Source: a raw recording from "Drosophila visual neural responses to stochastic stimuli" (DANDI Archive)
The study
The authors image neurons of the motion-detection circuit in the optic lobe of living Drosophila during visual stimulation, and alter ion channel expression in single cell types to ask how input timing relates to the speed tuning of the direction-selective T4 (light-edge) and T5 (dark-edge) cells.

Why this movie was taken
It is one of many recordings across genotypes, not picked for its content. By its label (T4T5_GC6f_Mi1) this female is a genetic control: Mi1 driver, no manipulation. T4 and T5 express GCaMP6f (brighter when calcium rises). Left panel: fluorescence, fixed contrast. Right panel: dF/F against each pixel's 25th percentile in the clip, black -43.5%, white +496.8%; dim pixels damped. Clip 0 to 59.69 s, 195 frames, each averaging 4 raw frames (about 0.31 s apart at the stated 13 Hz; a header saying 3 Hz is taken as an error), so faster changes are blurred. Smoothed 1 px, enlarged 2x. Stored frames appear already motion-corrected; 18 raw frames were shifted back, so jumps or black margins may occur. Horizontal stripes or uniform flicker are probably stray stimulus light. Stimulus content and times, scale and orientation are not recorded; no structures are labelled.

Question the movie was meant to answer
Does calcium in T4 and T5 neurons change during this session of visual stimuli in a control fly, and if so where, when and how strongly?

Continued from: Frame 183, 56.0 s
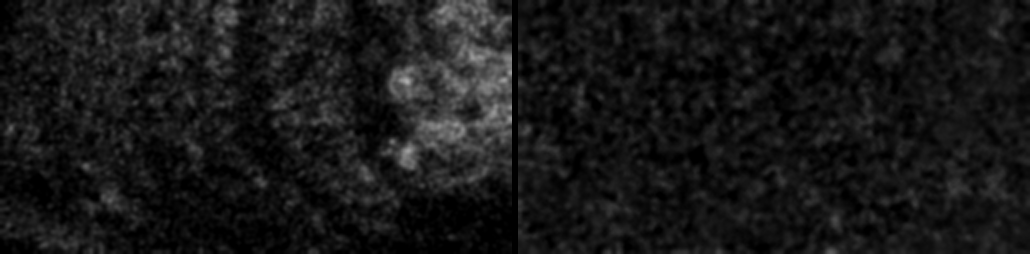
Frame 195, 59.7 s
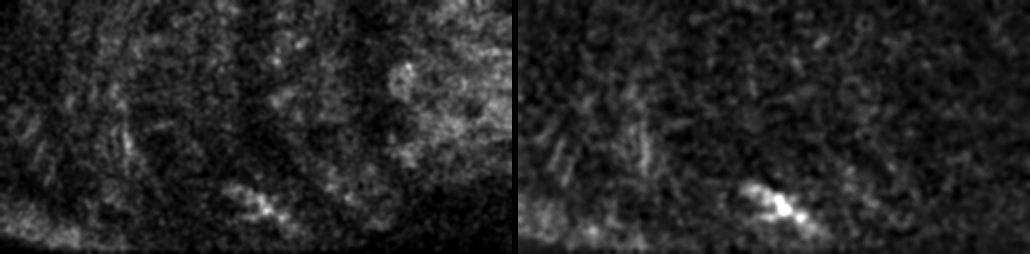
T4/T5 neurons enter a fifth episode, and the clip ends with it still under way. Calcium begins rising at 56.6 s, close to the time I predicted, which strengthens the case for timed stimulation. The band farther from the dense mass starts first, with a beaded process near its tip and a deeper patch, both stronger at 57.2 s. As these fade, the neighbouring band's tip leads at 57.8 s, then narrows to a rim hook by 58.5 s. By 59.1 s puncta lie along the imaging boundary, and at 59.7 s an intense oblique cluster appears back in the farther band.

This is the opening of the first episode played again 48 s later, site by site: tip patch, oblique process, rim hook, boundary spots, then the cluster where the hairpin neurite lit at 11.7 s. Light in the empty region climbs again too. A stimulus cycle repeating every 48 s explains this far better than spontaneous activity, and suggests a bright edge driving T4 in the same order as before.

The cluster is bright in raw fluorescence, supporting calcium entry, though the dense mass changes outline from 57.5 s, so focal shift may add to it. The straight process persists from 57.8 s, making an axonal signal more plausible than I judged at 48.3 s, but its parallel streaks keep focal shift possible.

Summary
T4 and T5 compare inputs from neighbouring retinotopic columns. From other work, T4 responds to moving brightness increments and T5 to decrements, each preferring one direction (PMC5582866). Here their arbors settled to rest after a weak, widespread signal at 0.3-1.2 s and one spot that lasted to about 5 s, then became active in five episodes starting near 9, 21, 33, 45 and 56.6 s. In the first two, calcium rises moved along two roughly parallel bands toward the field edge (11.7-15.4 s and 23.4-26.8 s). In the third and fourth they ran the other way, from the field edge toward the arbor tip (32.6-35.1 s and 44.9-48.3 s). The fifth repeated the opening of the first, site by site, 48 s later. Many sites cleared within about a second; a few stayed raised for several. The dense mass is probably cell bodies in the lobula plate cortex, where T4 and T5 somata lie (PMC6797552): single rounded profiles rose about 40-60% in some episodes while neighbours stayed flat. The likely cause is bright and dark edges alternately crossing the eye.

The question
Largely answered. Calcium in T4/T5 arbors clearly changes, locally and repeatedly. The resting frame at 0.0 s contrasts with strong boutons in both bands at 13.5 s, a lobed cluster at 46.2 s and an oblique cluster at 59.7 s, all bright in raw fluorescence too. The strongest sites reach the top of the display in the first episode, so rises there are probably several hundred percent, but small, and approximate given the 25th-percentile baseline and damping. Stimulus times are not recorded, but light in an empty part of the field, probably stray from the display, rises with the first, third and fifth episodes and falls with the second and fourth. Three other control flies show the same light cycle, and one of them also becomes active near 12, 24, 34 and 47 s. With the 48 s repeat, this makes visual responses very likely, and suggests T4 dominates the odd episodes and T5 the even ones. Neither cell type is labelled, and direction selectivity and speed tuning still can't be judged. Tissue movement makes the thin streaks unreliable.

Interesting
1. Both bands carry sweeps in opposite directions, and some boutons of the farther band light in both the first and third episodes. A single lobula plate layer should favour one direction, so each band may hold two layers with opposite preferences; their place beside the cell bodies makes dendrites less likely. Reversal is sure; its meaning is a guess. Test with layer markers, subtype-specific GCaMP and logged edges moving in opposite directions.

2. Some boutons stay raised for seconds while their neighbours clear (13-15 s, 26-29 s, 36-38 s), and one site at the field edge does so after several episodes. This could mean repeated drive, slow calcium extrusion or focal drift. Sure of the persistence, unsure of the cause. Test with a calcium-insensitive red marker and voltage imaging during single edges.

3. One cell body responds strongly when the stray light rises (13-15 s and 34-38 s), and a different group when it falls (46-48 s). They might be T4 and T5 somata respectively. Low confidence, from a handful of cells; the first also rises weakly near 24 s. Test by labelling T4 and T5 separately while presenting only light or only dark edges.

